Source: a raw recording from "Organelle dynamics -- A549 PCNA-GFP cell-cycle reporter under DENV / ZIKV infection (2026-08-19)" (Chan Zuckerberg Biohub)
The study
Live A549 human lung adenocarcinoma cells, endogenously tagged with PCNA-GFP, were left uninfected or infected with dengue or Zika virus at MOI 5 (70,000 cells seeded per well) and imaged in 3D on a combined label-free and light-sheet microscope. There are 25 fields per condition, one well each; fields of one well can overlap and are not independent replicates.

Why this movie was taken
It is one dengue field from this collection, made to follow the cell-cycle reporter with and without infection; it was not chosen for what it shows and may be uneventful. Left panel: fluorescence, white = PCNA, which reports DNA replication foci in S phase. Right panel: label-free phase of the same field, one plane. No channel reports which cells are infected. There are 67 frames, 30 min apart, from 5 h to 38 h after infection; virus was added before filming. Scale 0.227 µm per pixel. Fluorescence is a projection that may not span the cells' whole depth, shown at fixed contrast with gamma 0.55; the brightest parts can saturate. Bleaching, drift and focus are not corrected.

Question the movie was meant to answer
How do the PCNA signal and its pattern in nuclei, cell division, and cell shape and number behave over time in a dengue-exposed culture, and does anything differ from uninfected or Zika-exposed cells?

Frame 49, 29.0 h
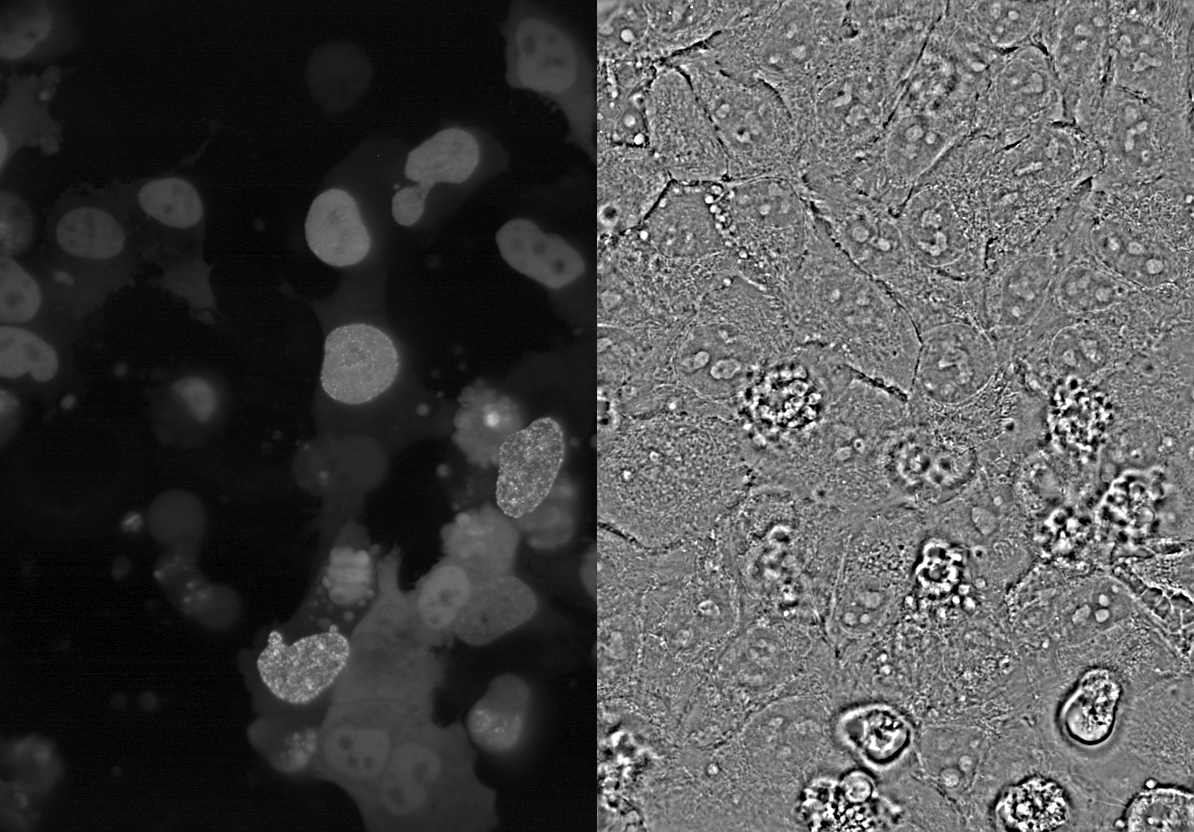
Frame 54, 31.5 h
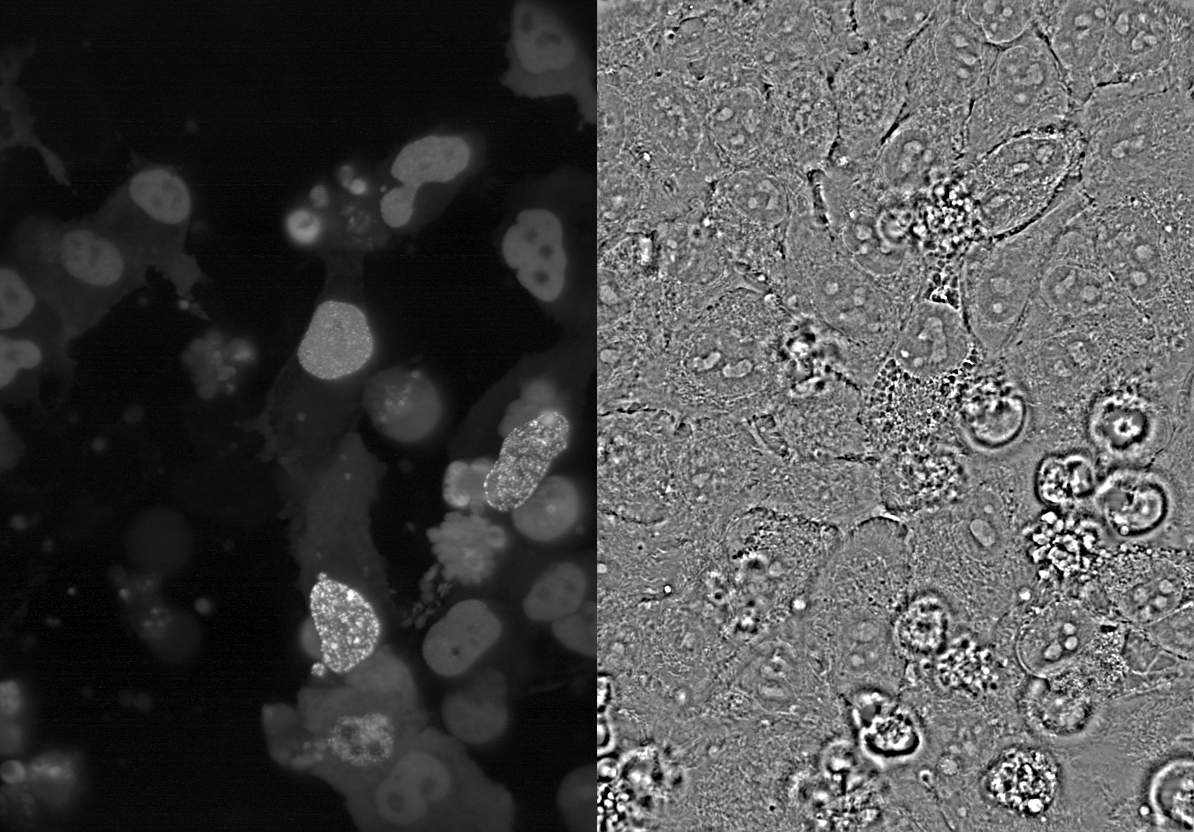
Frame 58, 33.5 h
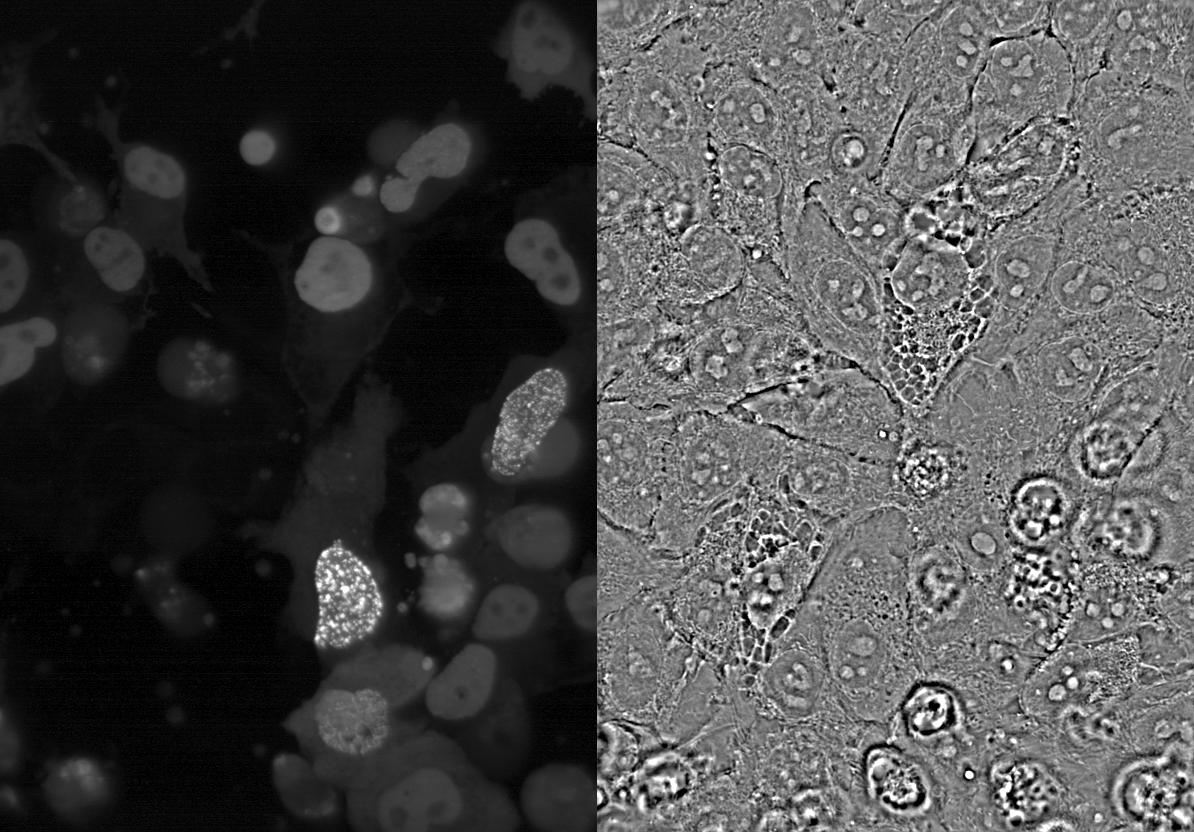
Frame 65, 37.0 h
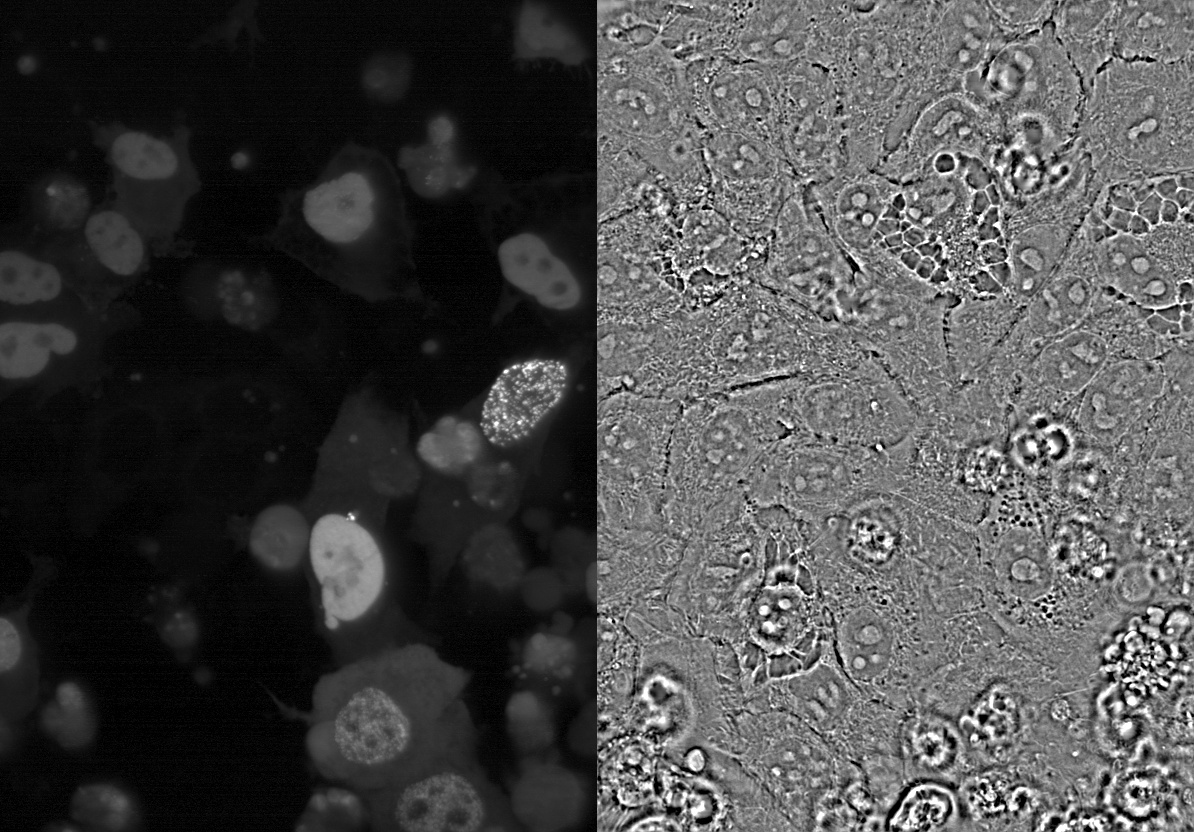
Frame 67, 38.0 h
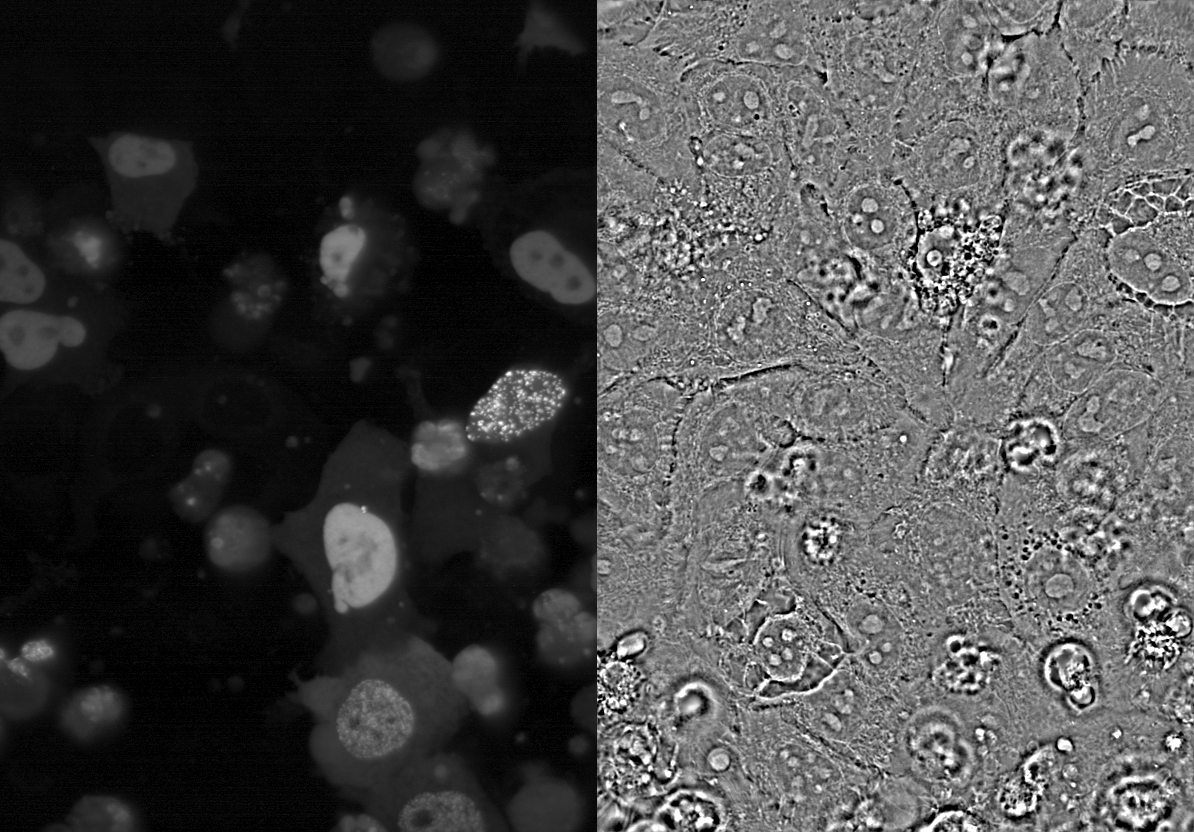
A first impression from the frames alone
Honeycomb cytoplasmic vacuolation in scattered cells, ending in collapse in two of them. Seen: fine granules below the central nucleus at about 31.5 h grow into a honeycomb that fills the cytoplasm. The nucleus stays outlined for about 6 h, then the cell contracts into a dense mass by 37.5-38.0 h. A lower-left cell vacuolates from about 32 h, a right-edge cell by 35 h and an upper-left cell by 36.5-37 h. The right-edge and lower-left cells persist. Established: ER-derived vacuoles and paraptosis-like death are described for Zika. Inference: swollen ER (the dengue replication site), endosomes or macropinosomes could each give this picture, and nothing here marks infection.

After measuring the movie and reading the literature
Dengue-exposed lung cells fill with honeycomb vacuoles
In three films from one dengue-exposed well, a few flat lung cells fill with closely packed clear vacuoles late in the film, and of ten such cells followed five were still vacuolated at the end, three collapsed, one seemed to lose its vacuoles about three hours before it too broke up, and one could not be settled.

Cause comes first as a limit: nothing marks infection, organelle or death type, and each condition is one well, so dengue as cause and every mechanism are untested.

What is seen is clear. In the main field a flat PCNA-tagged cell becomes granular at 30.5-31 h, shows distinct vacuoles at 31.5 h, is a polygonal honeycomb for hours and contracts at 37.5-38 h. A lower-left and a right-edge cell vacuolate from about 32 and 34 h and persist to the end; an upper-left cell does so weakly and contracts. So 4 of 4 reported cells are confirmed. An earlier example at the lower-right edge was missed and its fate is unsettled.

Honeycombs recur in 2 of 2 other dengue fields and were not found in 2 mock fields or 1 Zika field. In shuffled tiles scored before the key, honeycomb calls were 9 of 36 dengue, 0 of 24 mock and 0 of 12 Zika, but those 9 tiles hold only about 6 cells. Both mock fields contain small discrete vacuoles, and one was sparser, so density and well are confounded with virus.

Of 10 cells followed, 5 remained vacuolated when filming stopped, 3 collapsed, 1 is unsettled and 1, in DENV14, appeared to clear: texture fell from 43.4 to 20.9 between frames 51 and 54 with a stable control box. It broke up 3.5 h later, so clearing was not recovery, and an object count in a box around it did not show the change.

Could the display have made this? The fluorescence projection cannot, because the honeycomb is in the phase panel. The phase reconstruction may sharpen septa, yet neighbours in the same plane are smooth and frames are neither repeated nor shifted in brightness. A single plane could hide vacuoles that move out of it, which matters for the clearing case.

The organelle is open. ER swelling has flavivirus precedent; endo-lysosomal swelling suits the peripheral position and nearby dying cells, but adjacency was not tested. GFP exclusion looked likely by eye and failed to be established by correlation.

The record has no paper. The nearest papers opened are Zika paraptosis-like vacuolization in myoblasts, dengue vacuolation of monocytes and transient vacuoles with BK polyomavirus; the main Zika paper could not be opened. What is left as new is a half-hourly label-free time course in dengue-exposed A549 cells with mixed fates: a new case of a known kind.

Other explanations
1) ER swelling or paraptosis-like death in infected cells (0.4): for, known for Zika (PMC7508361) and a retained nucleus with late collapse; against, peripheral vacuoles sparing a granular perinuclear zone. 5 of 10 cells outlasting the film is neutral, because the film stops.
2) Endo-lysosomal or macropinosome swelling, perhaps from taking up debris or released virus (0.4): for, the peripheral position, and the central cell starts as its tagged neighbour breaks up (f51-53), with DENV14 and DENV128 cases beside dying cells; against, dying cells are common in these fields and adjacency was not tested against chance.
3) Well, density or general stress effect rather than dengue (0.25-0.3, overlaps 1 and 2): for, one well per condition, mock41 sparser, discrete vacuoles in both mock fields; against, no honeycomb in the Zika field, which was crowded and had many dying cells.
4) Reconstruction, filtering or focus artefact creating the honeycomb (under 0.03): neighbours in the same plane are normal and the pattern evolves over many frames. A focus change could however hide vacuoles, so it remains a rival for the clearing case.
5) Lipid droplets (under 0.05): would be expected to read bright if bright means denser here, as nucleoli do; inferred, not tested.
6) Apoptotic blebbing: common here but shows coarse bright blobs, not thin septa in a flat cell.

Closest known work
Nearest opened for flavivirus: PMC7508361 (passages): Zika in human myoblasts, caspase-independent cytopathic effect with paraptosis-like vacuolization and ER changes at 48 h. Same: massive vacuoles with a flavivirus. Differs: Zika, muscle, endpoint imaging.
Nearest opened for dengue: PMC8121593 (passages): dengue in whole blood vacuolates monocytes (82.5% vs 24.1% mock at 24 h), associated with TNF-alpha. Differs: blood phagocytes, no released virus, endpoint.
Nearest opened for transience: PMC11581322 (passages): BK polyomavirus uptake gives transient endo-/lysosomal vacuoles in a fraction of epithelial cells and focal vacuolization around lysed cells. Differs: DNA virus, very high dose, cells without gross damage afterwards.
Not opened: PMC5470047 (Zika massive vacuolization, EMBO J 2017): tried, not in the open collection, known only through citing papers; whether it tested dengue or A549 was not checked. Search openings only: PMC9555206, PMC7212415 and PMC5342458.
Left as new: only the half-hourly label-free time course in dengue-exposed A549 cells, with mixed fates.

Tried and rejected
Measurements that went against or did not support the reading: (a) the cluster detector gave late counts of mostly 7-54 in dengue, 0-6 in mock and 1-17 in Zika, but it also fires on dying rounded cells and peaked at 52 in the main movie at 20 h, before any honeycomb, so it is not a honeycomb count; (b) the Zika field was intermediate on it, from dying cells and small vacuoles seen at low magnification, so a brief Zika honeycomb could have been missed; (c) box counts showed no clear change for the lower-left and lower-right cells, and for the DENV14 cell the object count stayed 105-166 um2 through f42-54, so its clearing rests on texture and viewing; (d) phase-GFP correlation did not establish GFP exclusion; (e) the DENV14 cell that cleared was lost 3.5 h later; (f) DENV128 lower-left partly cleared at f59-60, then retracted, and is counted as collapse; (g) 2 discrete-vacuole tiles came from mock. Blind test limits: the detector favours edges, many tiles were partly padding, cells repeat, and culture look can betray condition. Overlap between the three dengue fields: correlation 21-32 against 256 for a known overlap, so none found, but they share one well.

